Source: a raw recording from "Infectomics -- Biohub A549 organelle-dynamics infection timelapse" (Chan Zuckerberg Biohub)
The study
Live A549 human lung adenocarcinoma cells carrying a fluorescent reporter are imaged in 3D over time on Mantis, a label-free and light-sheet microscope, uninfected or infected with Zika or dengue virus (MOI 5).

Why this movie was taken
It is one of 12 dengue fields with this marker, collected alongside 12 uninfected and 6 Zika fields to compare the reporter across conditions; it was not picked for an event and may be uneventful. Top panel: light-sheet fluorescence, green = G3BP1, a cytosolic protein that gathers in stress granules. The archive lists a viral sensor (magenta), but this well shows only background there, so no channel reports which cells are infected. Bottom panel: label-free phase of the same field, one plane. 22 frames, 27.8 min apart, from 5 h to 14.73 h after infection (taking the archive's hours post perturbation as the first frame); virus was added before filming. 0.190 µm per pixel. Fluorescence is a projection that may not span the full cell depth, shown at gamma 0.7 with fixed contrast; the brightest parts can saturate. Bleaching, drift and focus are uncorrected. Fields of one well may overlap.

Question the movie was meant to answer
Does the distribution or brightness of G3BP1, or the cells' shape and behaviour, change over these hours of dengue exposure, and if so when and in which cells?

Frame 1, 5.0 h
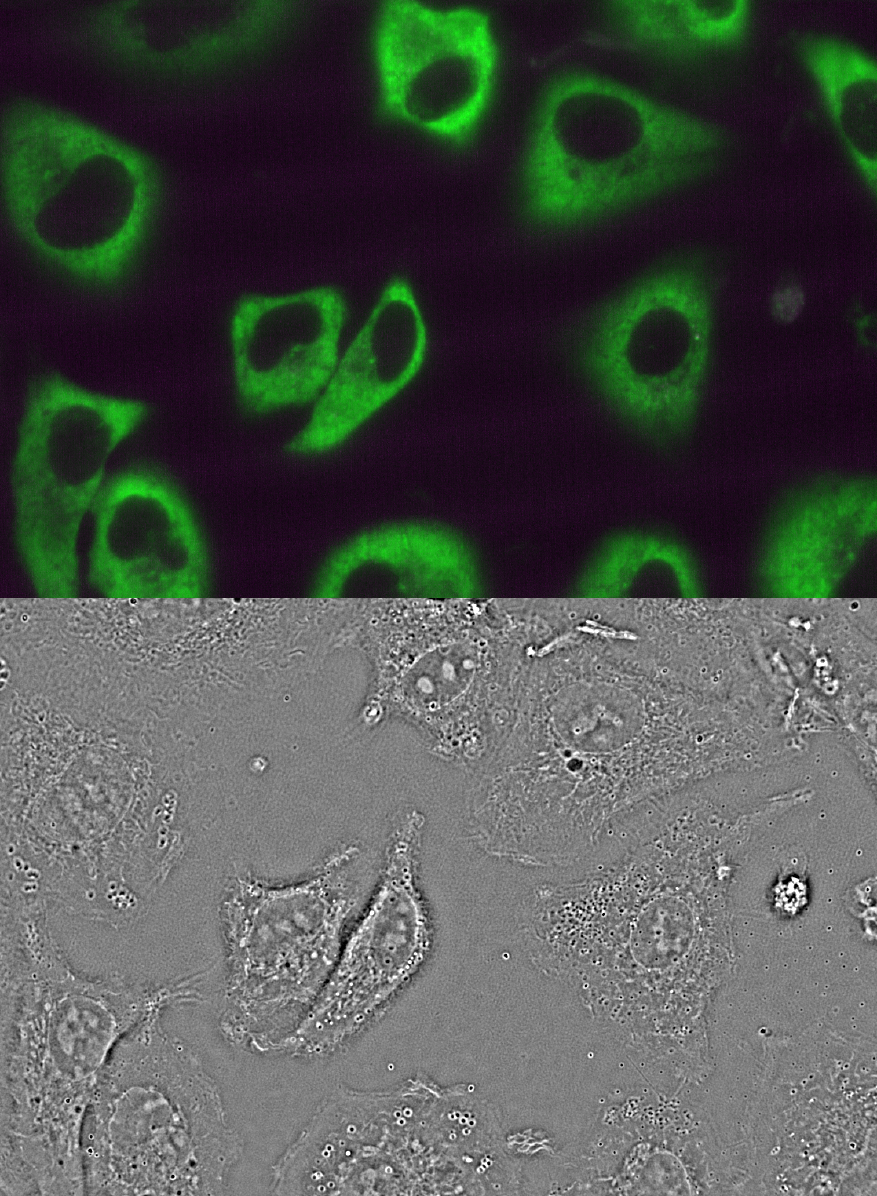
These are A549 lung epithelial cells, spread flat and migratory, exposed to dengue virus about 5 h ago. Their reporter, G3BP1, is an RNA-binding protein that normally stays dispersed in the cytosol while ribosomes occupy most mRNA. When stress kinases such as PKR, which senses double-stranded RNA, phosphorylate eIF2α, initiation stalls, ribosomes run off, and G3BP1 condenses with the exposed mRNA into stress granules. Dengue replicates its RNA on remodelled ER membranes, and in other work it often restrains this response, so granules, no granules or altered G3BP1 levels are all plausible here.

At this point the cells look unstressed. G3BP1 fills the cytoplasm diffusely, is excluded from the nuclei, and fades toward the margins where the cells thin into lamellae. The triangular cell right of centre has one tiny G3BP1 spot beside its nucleus; a lone punctum is not a stress-granule response, though it is worth following. Phase shows intact nuclei with distinct nucleoli, many small vesicles or lipid droplets, and broad attached edges. Two small, closely apposed cells may be recent daughters. The compact granular body without clear G3BP1 is probably a dead-cell remnant. Infection is probably still early, but nothing here identifies which cells carry virus.

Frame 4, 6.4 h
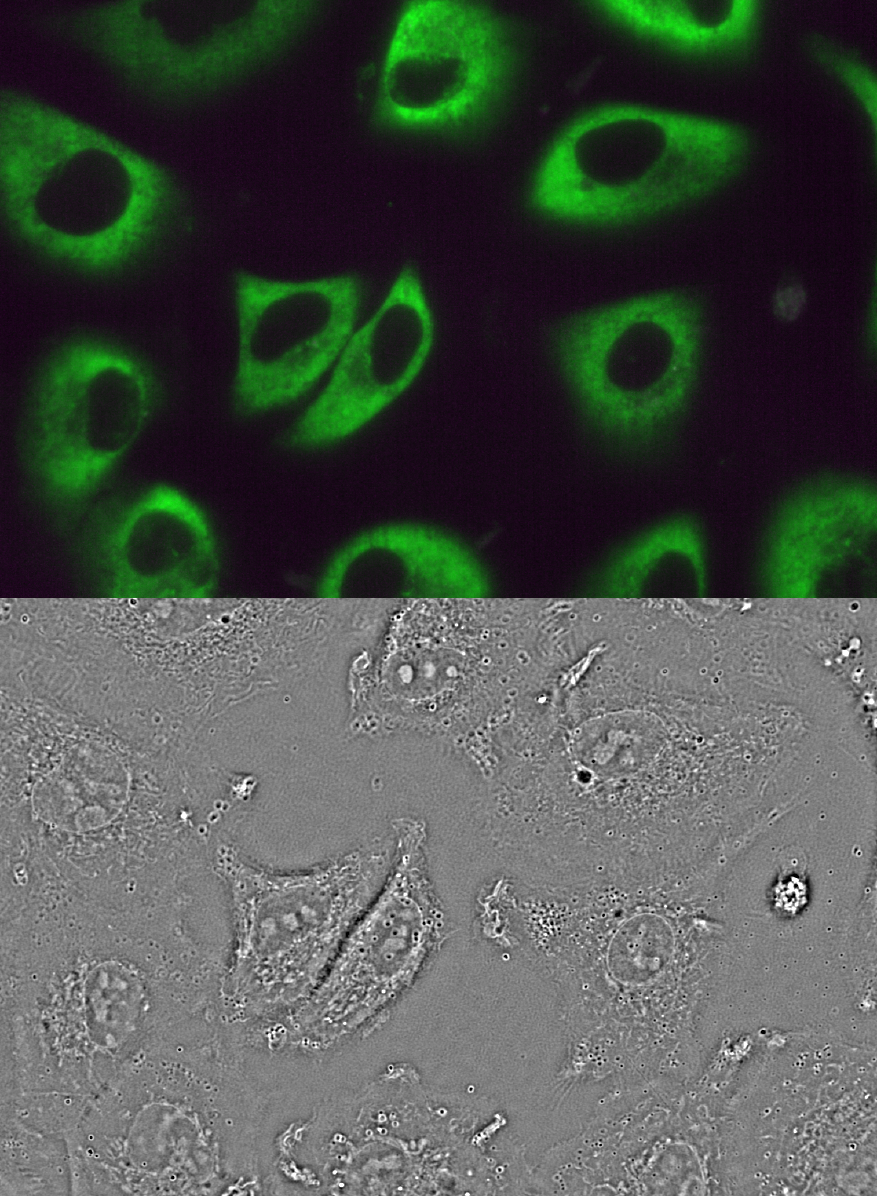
The cells keep remodelling and crawling, and their G3BP1 stays dispersed, so there is still no sign of a translation-arrest response at 6.4 h. The lower-left cell loses the pointed G3BP1-filled projection it held toward the central pair. Its nucleus shifts toward that side, leaving most of the thick, granular cytoplasm on the other. The triangular cell draws in its margins, and the cell above it becomes spindle-shaped in G3BP1, although phase still shows a broad thin sheet around it. This suggests that the thick cell body is being reshaped while the lamella stays attached. Actomyosin contraction and adhesion turnover probably drive these changes, as in ordinary A549 motility; nothing here ties them to dengue.

A few faint specks lie beside some nuclei, including the lower-left cell's, but none enlarges or multiplies into an unmistakable granule response. The central pair stay side by side, and nucleoli remain distinct. Early infection, effective viral restraint of stress granules, or no infection in these cells would all fit.

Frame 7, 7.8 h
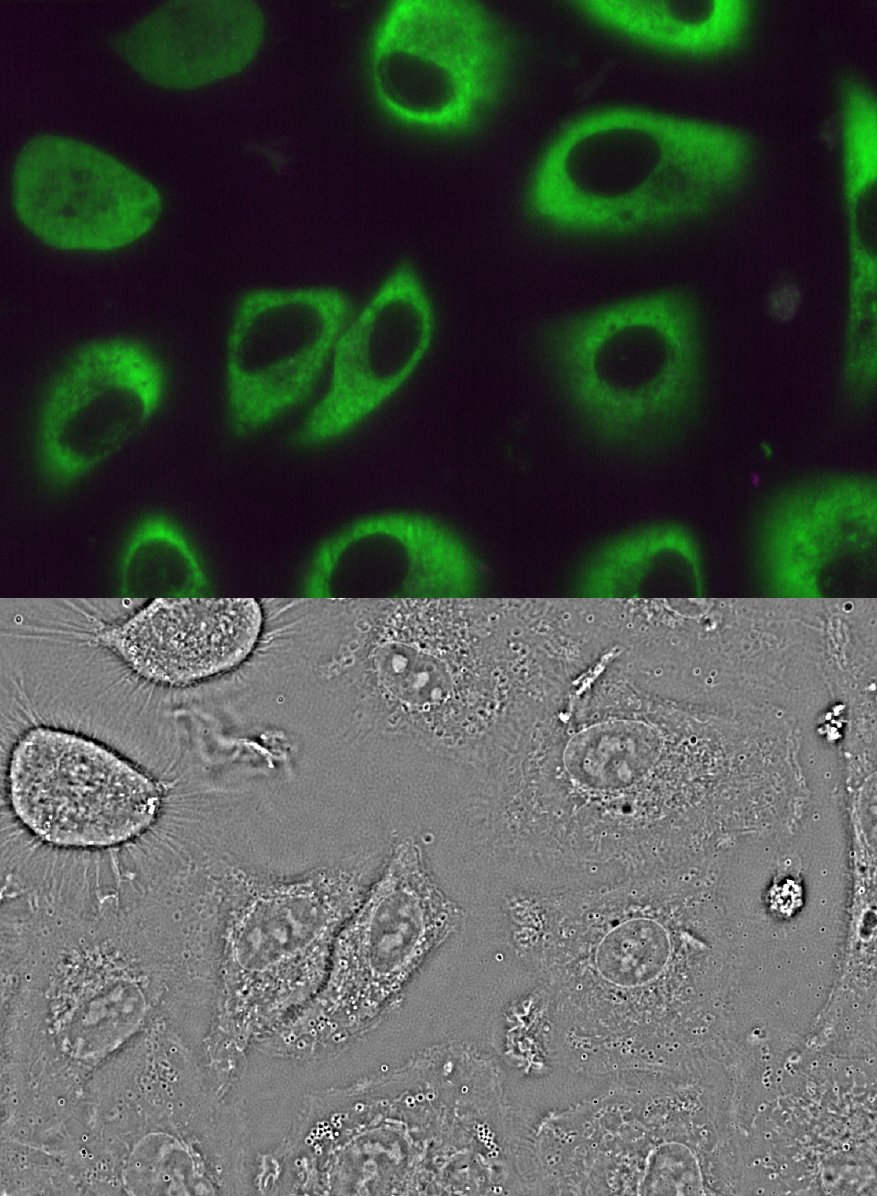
Two neighbouring cells at the upper left have probably entered mitosis together. At 7.3 h both were still flat, with G3BP1 kept out of their nuclei; by 7.8 h both have pulled in their lamellae, leaving radiating retraction fibres on the substrate. Phase no longer resolves a nucleus or nucleoli, and G3BP1 spreads through the whole body, as expected once the nuclear envelope breaks down and cytosol mixes with nucleoplasm. Small G3BP1-poor patches in the more fully visible cell may be condensed chromosomes, though no metaphase plate is evident. Cortical actomyosin and osmotic pressure typically drive such rounding. Near-synchrony could mean they are sisters.

Early death is the main alternative, but smooth outlines, retained G3BP1 and absent blebs argue against it; division would settle it. This redistribution is not a stress-granule response, since G3BP1 stays uncondensed. The other cells keep nuclear exclusion and dispersed G3BP1 while an elongated cell moves in at the right edge.

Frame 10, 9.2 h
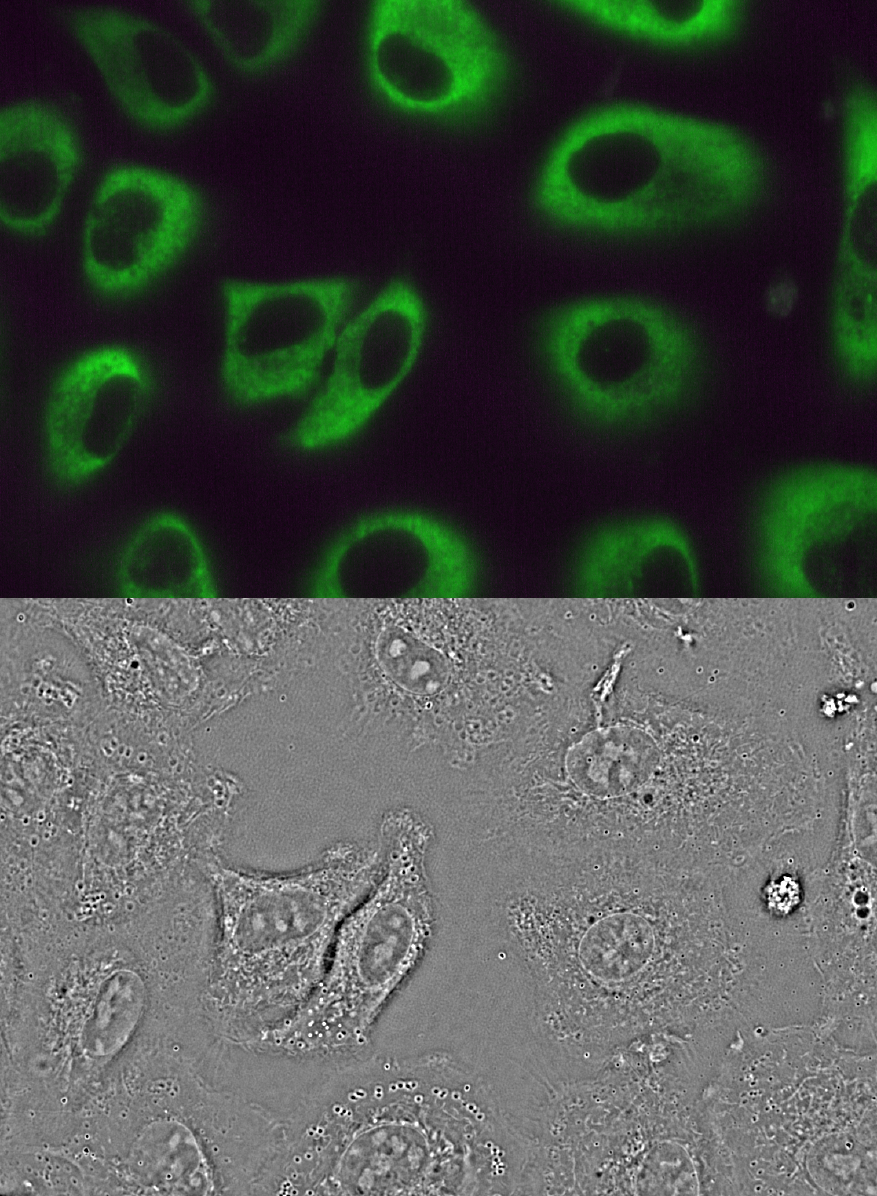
Both rounded cells complete division, so mitosis is confirmed and early death ruled out. By 8.2 h each has split into two, with rough, ruffled surfaces typical of cortex and membrane being reorganised as daughters respread. Half an hour later all four daughters are flattening, and G3BP1 is again kept out of their nuclei. Envelopes probably re-form tightly around compact chromatin, leaving little cytosol inside; the nuclei then swell by selective import while G3BP1 stays outside. The upper daughters remain dimmer than the lower pair, as their mothers were, which suggests inherited reporter level rather than a new change.

Completing division argues against severe stress or arrest in these lineages, but cannot show that they are uninfected. The central pair draw in their edges and a cleft opens at their lower end, so contact between them is partly loosening. At 9.2 h G3BP1 remains dispersed in every visible cell, with no granule response.

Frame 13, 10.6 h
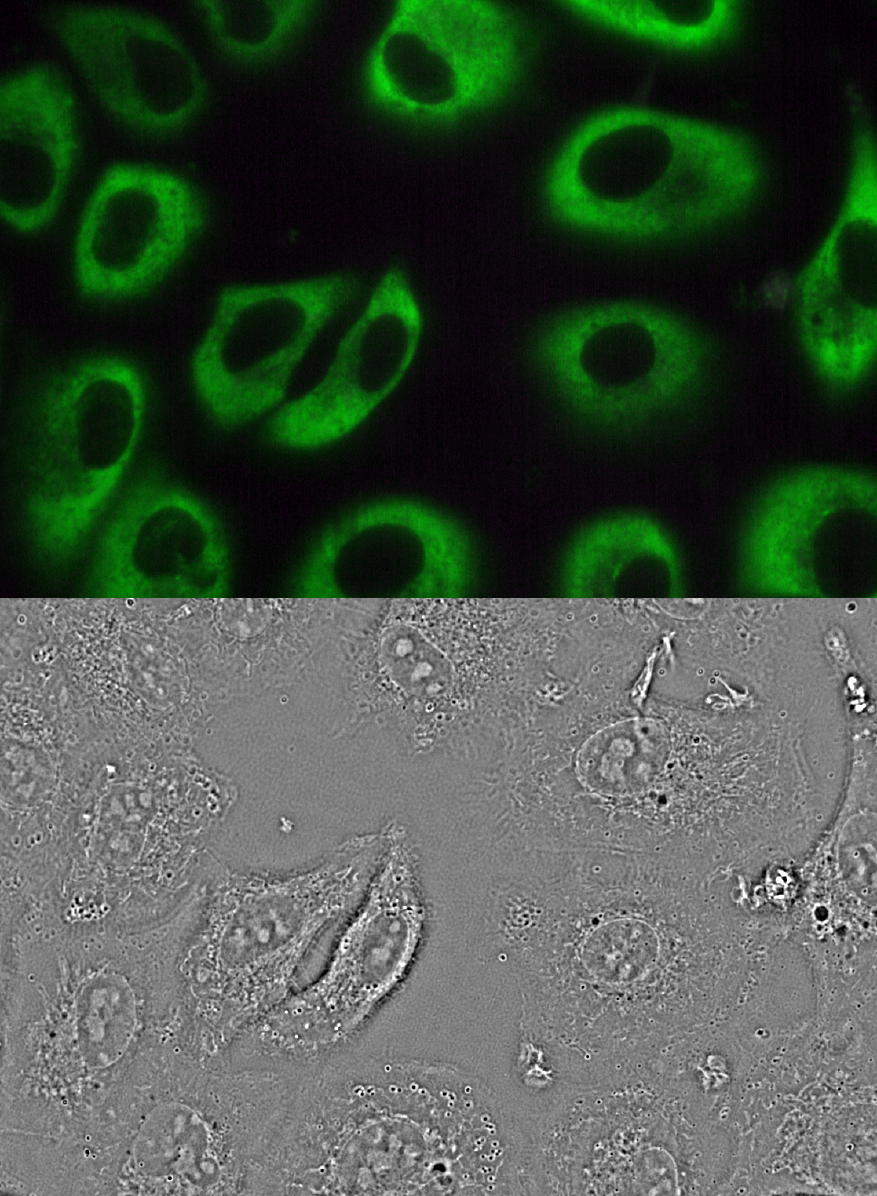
The youngest cells settle back toward interphase while their neighbours keep remodelling, and G3BP1 still shows no stress-granule response at 10.6 h. In the lower daughter nearest the central pair, the nucleus goes from an irregular, lobed outline to a smoother oval that excludes G3BP1. Chromatin decondensation and nuclear import probably expand and smooth the new envelope. The dimmer daughter above also broadens as it respreads.

The lower-left cell partly reverses its earlier compaction: phase shows its granular cytoplasm spreading down past the nucleus between 9.6 and 10.1 h, probably as adhesions let thick cytoplasm flow into that side. G3BP1 broadens there more abruptly, but a haze appears around the neighbour at the same time, so a lower sampled slice probably exaggerates the spread. The central pair now bow apart along their middle while staying close at both ends, so their contact is partial and shifting.

The right-edge cell moves further in, with a trailing tail, and by 10.6 h its flank meets the granular remnant, which had lain still until then. Its rounded vesicles or droplets, already present before that contact, exclude G3BP1. None of this is specific to dengue, and infection status remains unknown.

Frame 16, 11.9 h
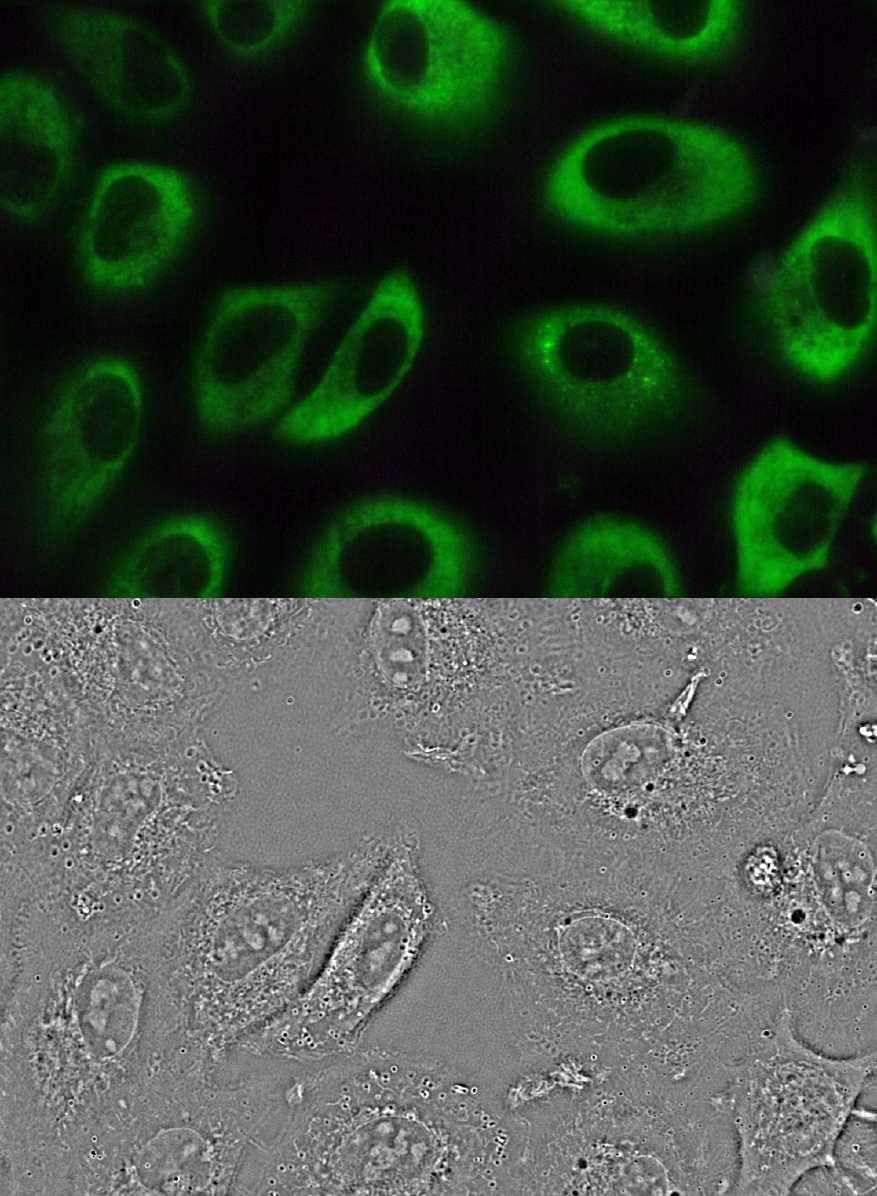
One cell has begun condensing G3BP1, the first convincing stress-granule-like response in this field. The formerly triangular cell right of centre shows only faint specks at 11.0 h, many small perinuclear puncta at 11.5 h, and brighter, more numerous foci on both sides of its nucleus by 11.9 h. This order fits nucleation followed by growth or fusion as stalled initiation releases mRNA to bind G3BP1. PKR sensing of dengue RNA is a plausible trigger, but another stress could do the same, and this cell's infection is unconfirmed. The foci could also be RNase L-dependent bodies, small G3BP1 puncta that A549 cells make on sensing double-stranded RNA, without needing PKR (PMC7008361). Its neighbours stay mostly diffuse, so the response is cell-specific; the shared medium or light alone would not easily explain it.

The lower-right cell meanwhile divides. It rounds by 11.0 h, leaving retraction fibres, and by 11.5 h it is blebbing and joined through a narrow neck to a second G3BP1-filled body at the field edge, as expected of a cleavage furrow. By 11.9 h it respreads with a small, G3BP1-poor nucleus, and a thin bridge still runs from it toward the sister, which lies mostly out of view.

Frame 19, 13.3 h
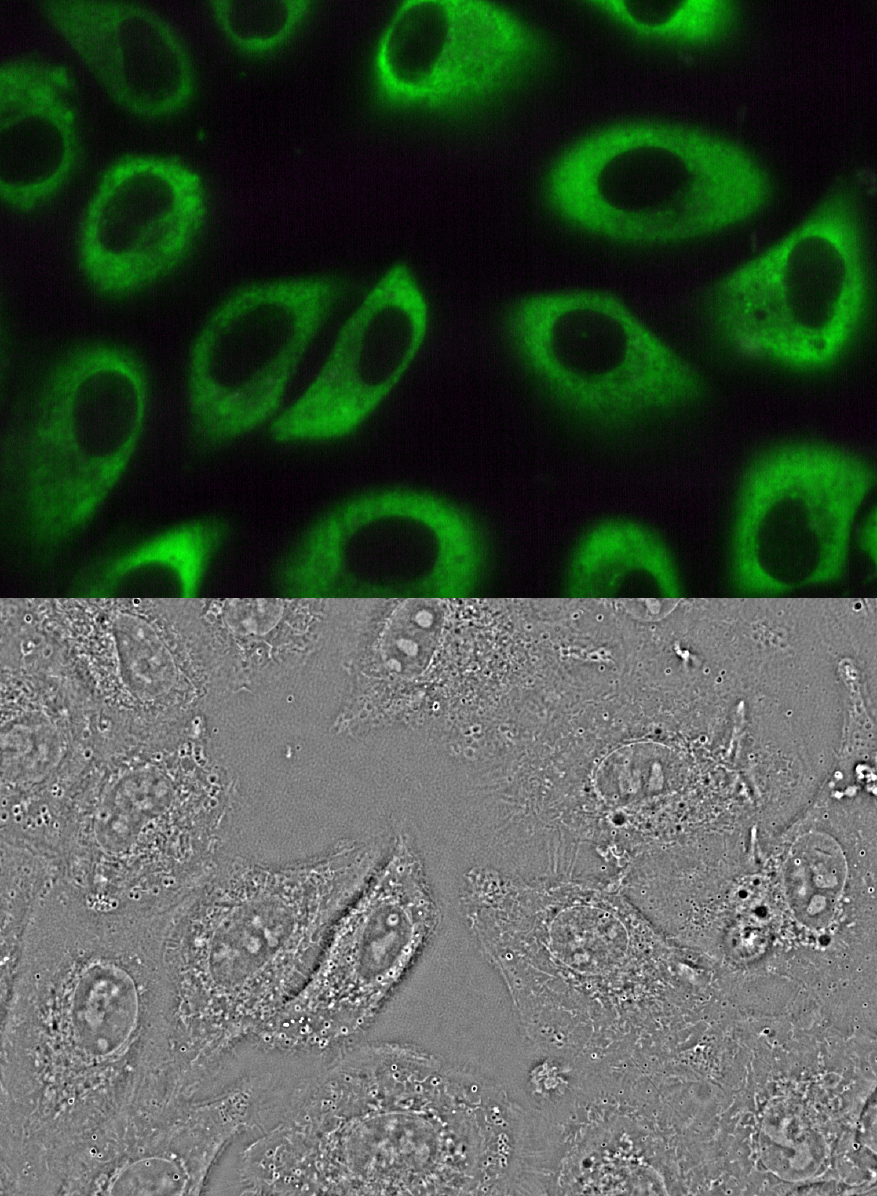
The cell that condensed G3BP1 reverses the response, so its granules look like a transient translational arrest rather than terminal damage. Foci spread around the nucleus and are strongest at 12.4 h, become fewer and weaker by 12.9 h, and are essentially gone by 13.3 h. Diffuse G3BP1 also brightens in this cell from 12.9 h, but its neighbours brighten in step, so that rise probably reflects sampled depth and does not measure release from granules. What favours real dissolution is that the foci stay absent while the surrounding cytoplasm remains well sampled. GADD34–PP1 probably dephosphorylates eIF2α, letting mRNA return to ribosomes and release G3BP1. In hepatitis C infection, GADD34 induction underlies repeated granule cycles (PMC4996823); dengue or a brief unrelated stress could explain this single pulse. The cell also regains a triangular body, and its nucleus stays intact.

The lower-right daughter keeps spreading and its nucleus enlarges, while its sister shows at the field edge, as expected after division. The right-edge cell probably drags the granular remnant along its surface: in phase the remnant shifts about 14 µm from one end of the cell's leading flank to the other between 12.4 and 13.3 h. That fits adhesion to a moving cell, and uptake is unproven. A few specks beside one of this cell's vacuoles do not yet amount to a granule response.

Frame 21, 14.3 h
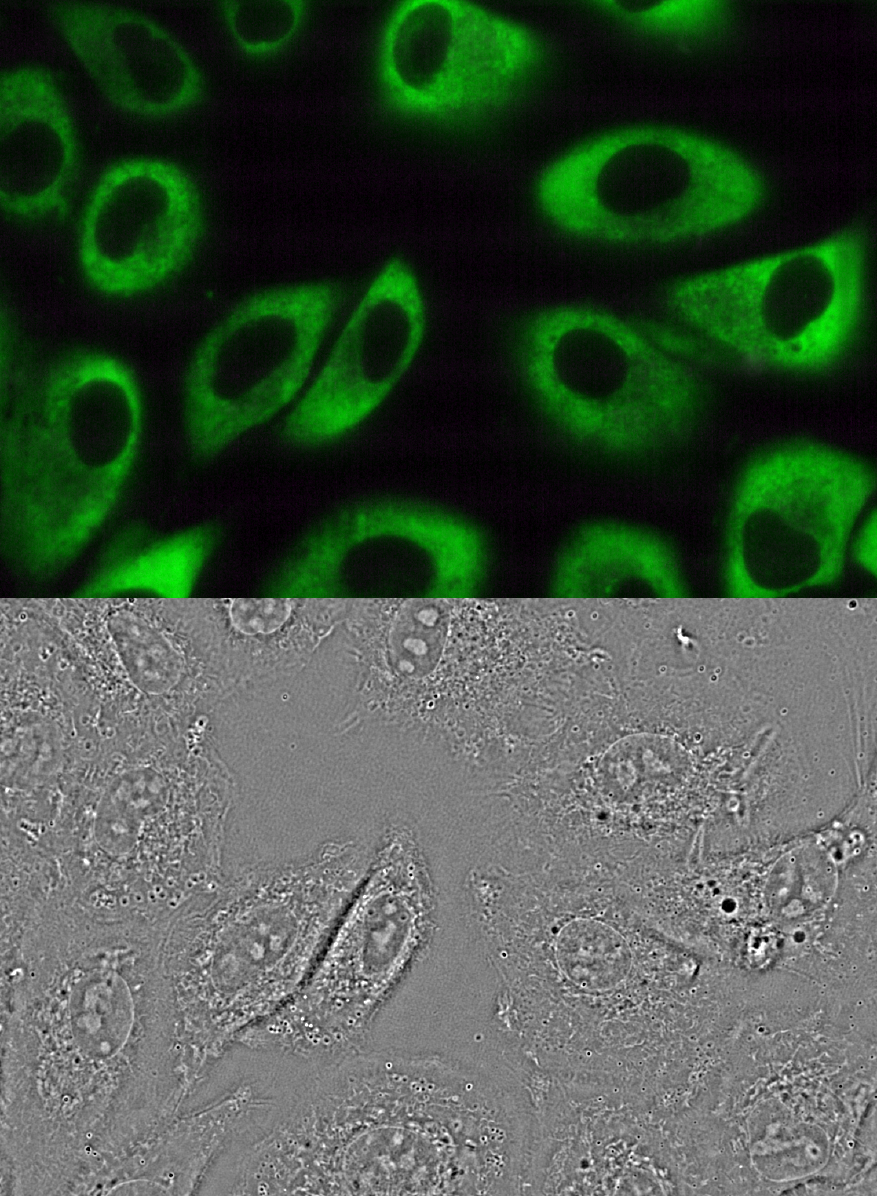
The cell that made granules stays recovered: G3BP1 is diffuse through 13.8 and 14.3 h, and its nucleus and nucleoli remain intact as the body rounds out. With no second pulse so far, translation has probably resumed; nothing yet suggests the repeated cycles known from hepatitis C.

The right-edge cell changes most. It retracts its upper tail, leaving thin fibres on the substrate and carrying the attached vesicle-like bodies toward the nucleus, while its G3BP1-filled front narrows and advances toward the recovered cell. Rear release with frontal advance fits actomyosin-driven migration. Its nucleus is notched on the rear side at 13.8 h and still shallowly indented there at 14.3 h. G3BP1-rich cytoplasm fills the hollow, so uneven cytoskeletal force during the turn is a likely cause; the nearest G3BP1-poor vacuole lies separately, beyond the nucleus's lower pole. Specks beside another vacuole at 13.8 h do not grow into granules by 14.3 h. The granular remnant stays at the cell's margin, so engulfment remains unproven.

The lower-left cell probably has not spread. Its G3BP1 reaches the field edge at 14.3 h, but phase shows its granular cytoplasm unchanged, and several other cells also look broader, so a lower sampled slice is the simpler reading. Elsewhere G3BP1 stays dispersed, giving no sign of a spreading response.

